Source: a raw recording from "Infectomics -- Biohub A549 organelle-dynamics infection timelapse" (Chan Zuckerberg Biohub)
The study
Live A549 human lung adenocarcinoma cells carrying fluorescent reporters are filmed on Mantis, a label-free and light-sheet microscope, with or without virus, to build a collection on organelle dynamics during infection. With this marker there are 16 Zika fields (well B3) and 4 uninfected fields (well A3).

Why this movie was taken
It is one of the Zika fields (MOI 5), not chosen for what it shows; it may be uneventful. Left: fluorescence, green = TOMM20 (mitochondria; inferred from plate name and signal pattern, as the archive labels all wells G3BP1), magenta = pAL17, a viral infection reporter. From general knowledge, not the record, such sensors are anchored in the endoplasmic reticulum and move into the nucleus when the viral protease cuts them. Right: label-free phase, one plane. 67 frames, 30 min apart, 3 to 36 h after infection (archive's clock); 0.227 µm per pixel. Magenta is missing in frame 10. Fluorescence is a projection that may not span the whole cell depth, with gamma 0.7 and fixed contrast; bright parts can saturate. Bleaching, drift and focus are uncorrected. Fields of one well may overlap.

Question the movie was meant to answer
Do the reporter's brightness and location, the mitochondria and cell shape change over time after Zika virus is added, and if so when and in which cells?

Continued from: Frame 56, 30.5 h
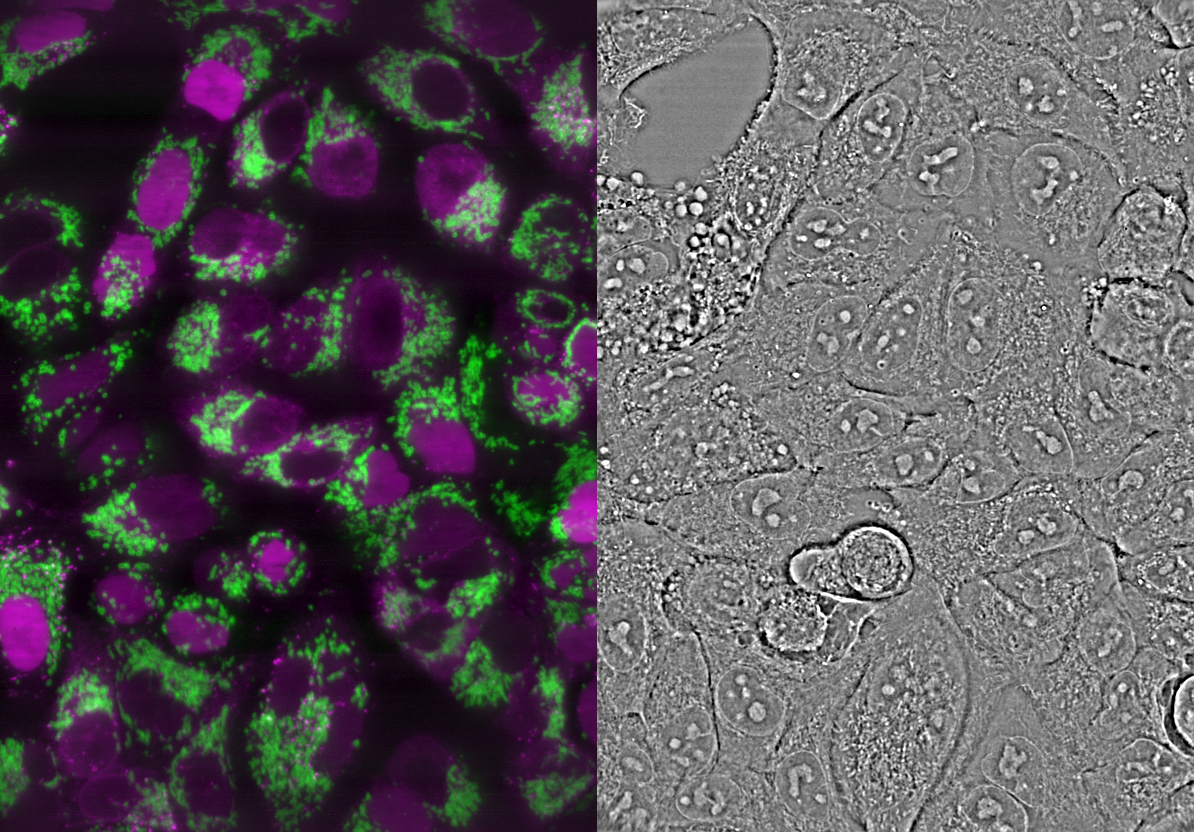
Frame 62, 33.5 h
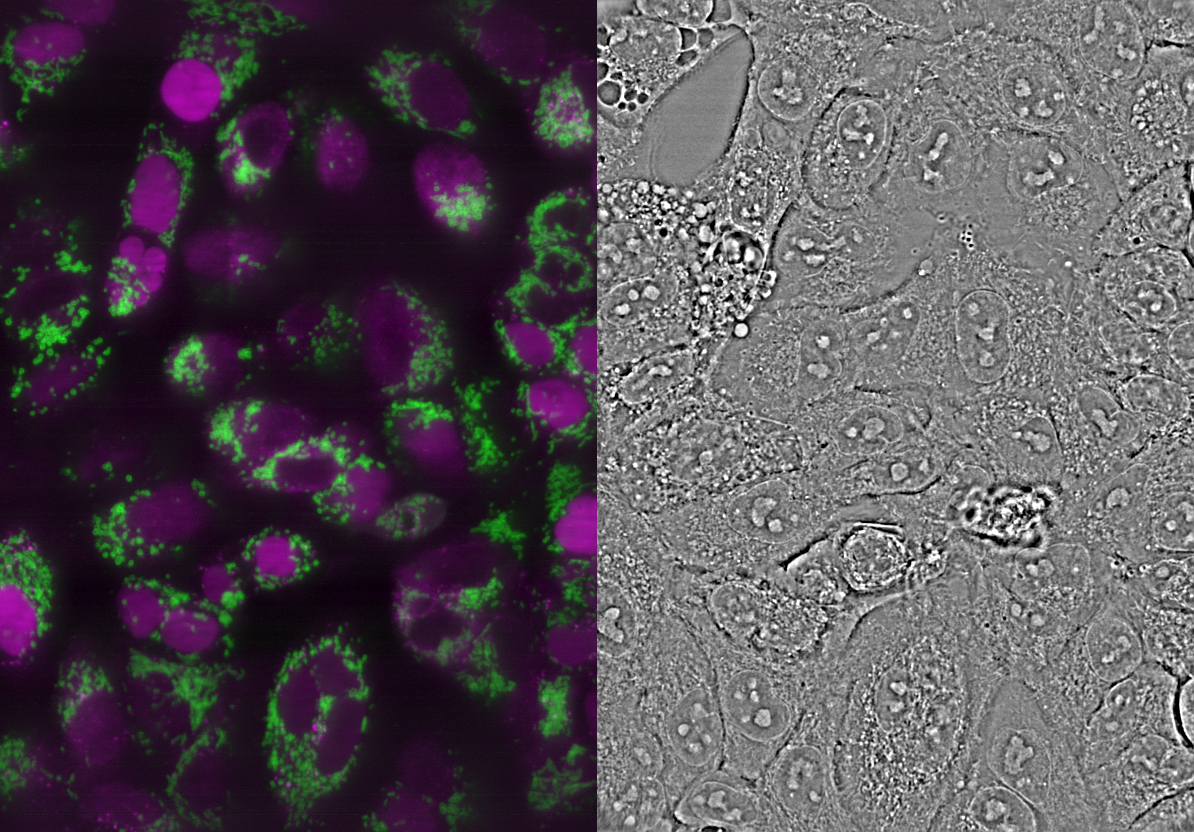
One cell in the lower half of the sheet dies, probably by apoptosis. It is flat at 31 h, a cluster of refractile beads by 31.5 h and a shrunken, unrecovered mass at 33.5 h, with short TOMM20 rods left inside a diffuse haze. Its nucleus held little pAL17 beforehand, so this death neither tracks the strongest reporter signal nor needs to be viral.

Across the upper gap, a recently spread daughter with moderate nuclear pAL17 gains small vacuoles at 31.5 h that are large by 32 h, and a cell above it vacuolates too. Zika can cause ER-derived vacuolation in other cells (PMC6971992), but stress could too.

The other probable infected cells survive. At the blebbed edge, the compact cell's nucleus remains deeply lobed, with a small reporter-filled body beside it at 32 to 32.5 h, probably a bleb; the uppermost nucleus of the elongated pair rounds. The gap cell's larger body starts spreading with its pAL17 core intact, and by 33.5 h its smaller body also shows a small filled nucleus. The neighbouring contracted cell flattens by 33 h, arguing for viable recovery. Dimming of several central cells at 33.5 h is abrupt and shared, probably focus.

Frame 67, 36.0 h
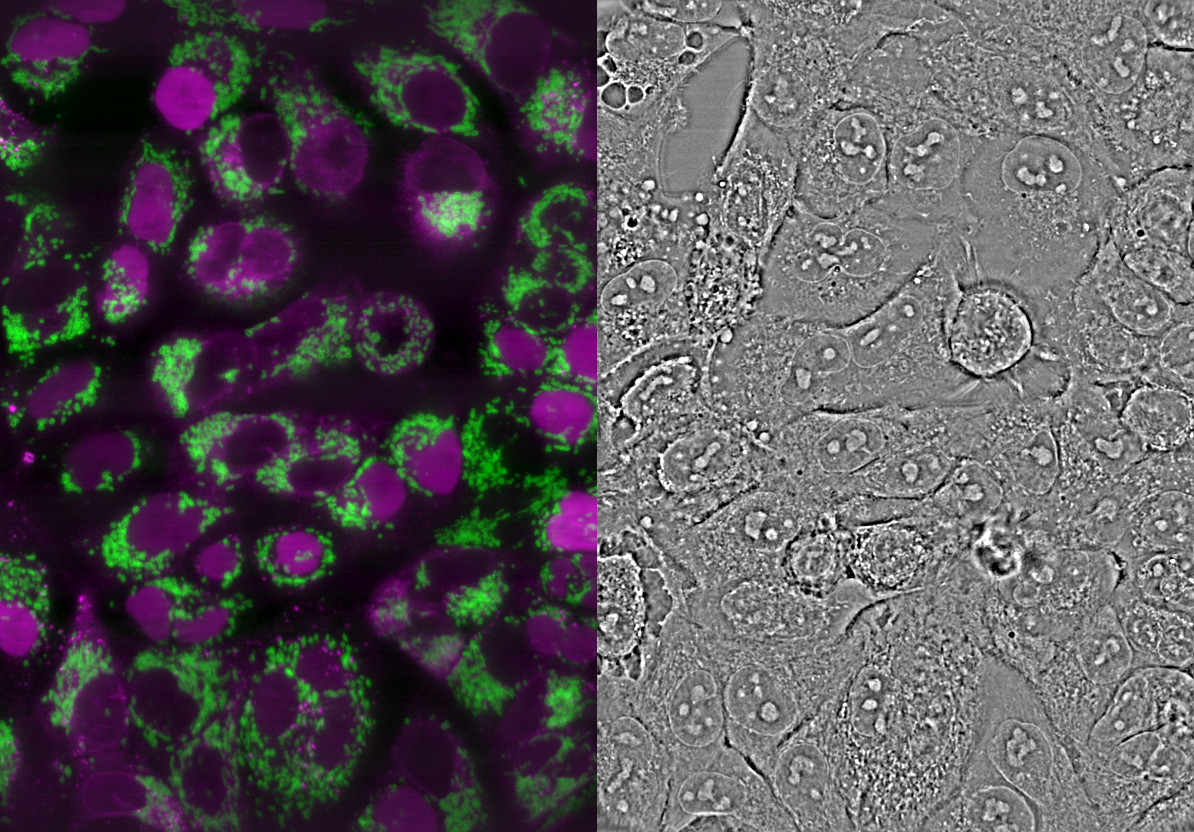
One more reporter-dim cell probably enters mitosis as the movie ends. It is the remaining right-hand cell of the droplet-rich pair, whose partner divided at 23.5 h: flat at 35 h, contracting by 35.5 h and a sphere on retraction fibres at 36 h, its TOMM20 broken into short pieces around a dark centre. The dead cell's mitochondrial haze fades out as its remains shrink.

The gap cell's smaller body keeps its own compact pAL17 core, so both products of that division have nuclei, yet both are still rounded at 36 h, over seven hours after separating. At the blebbed edge, the compact cell's nucleus is less lobed by 36 h, so its lobing varies. The tall, puncta-rich cell retracts from 35.5 h, its nucleus still filled with reporter. Central cells recover brightness by 34 h, confirming focus.

Overall, bright nuclear pAL17 emerged from about 14 h and stood out in roughly twenty nuclei by the end, beside neighbours that stayed dim. Many mitochondria are now short beads or tiny rings rather than rods, in dim and bright cells alike, so this does not track the reporter. Protease cleavage is well supported by timing and selectivity, but not directly shown.

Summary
Zika copies its genome at the ER, where its protease cuts the viral polyprotein; a sensor like pAL17 should then leave the ER for the nucleus, as a similar reporter does in dengue-infected cells (PMC9640912). From 3 to about 12 h, A549 cells migrated and divided with only baseline nuclear haze and cytoplasmic pAL17 puncta. From 13 to 14 h, smooth nuclear pAL17 rose in a few cells. Four or five nuclei stood out at 18 h, about nine at 20 h, thirteen at 28 h and twenty at 36 h, beside neighbours that stayed dim. The first nuclei roughly doubled in brightness while their cytoplasm held level or later dimmed, as expected if reporter moved.

TOMM20 marked rods and threads around nuclei, breaking into scattered pieces in mitotic cells; late in the movie many mitochondria were short beads or rings. Division continued throughout, including waves at 22 to 25.5 h. One reporter-dim cell died by 31.5 to 33.5 h. My elongated "binucleate" cell was probably two neighbouring cells, since each nucleus has its own mitochondria by 28 to 36 h, and the droplet-rich one certainly was two.

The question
Yes for the reporter. Nuclear filling begins at 13 to 14 h in the gap cell and elongated pair, by 16 to 18 h in an opposite-edge and the compact edge cell, about 20 h in the tall cell, then spreads. Two uninfected fields checked at the same times show none or one such nucleus at any time, and another Zika field repeats the rise. Focus, bleaching or rising expression explain this poorly. Protease cleavage is the likeliest cause, though inferred; reporter-poor cells could be infected unseen, so the number infected is uncertain.

Mitochondria become somewhat rounder with time. The same drift occurs in uninfected cells and is only slightly larger in the two Zika fields, all from one well, so it is at most weakly linked to infection. Shape changes mostly accompany mitosis, migration or blebbing. Large vacuoles appeared from 31.5 h in two cells, one with moderate nuclear pAL17, but smaller ones also occur in uninfected cells.

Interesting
1. Nuclear reporter does not prevent mitotic entry. Two of the earliest cells to fill, the gap cell and the opposite-edge cell, rounded at 27 to 28 h, over ten hours after filling. Reporter refilled their daughters' nuclei, while a reporter-poor neighbour dividing at 30 h gave dark nuclei. The gap cell's two unequal products were still round at 36 h. Entry is fairly sure; impaired exit is a guess. Track lineages with a chromatin marker and compare mitotic duration with uninfected cells.

2. Some mitoses were very slow: one edge cell stayed round from 9 to 13.5 h, and one sphere from 15 to 22 h, before yielding viable daughters. The delay is clear, but its cause could be virus, phototoxicity or ordinary A549 variation. Compare its frequency in uninfected fields, and test whether blocking the spindle checkpoint shortens it.

3. The compact edge cell, with a lobed nucleus that later filled with reporter, and its reporter-poor neighbour blebbed for many hours, then flattened and survived, while the cell that died was reporter-dim. Persistent blebbing may be stressed but reversible actomyosin contraction, with moderate confidence. Test this with a ROCK inhibitor and a caspase reporter, staining afterward for viral envelope protein and double-stranded RNA.

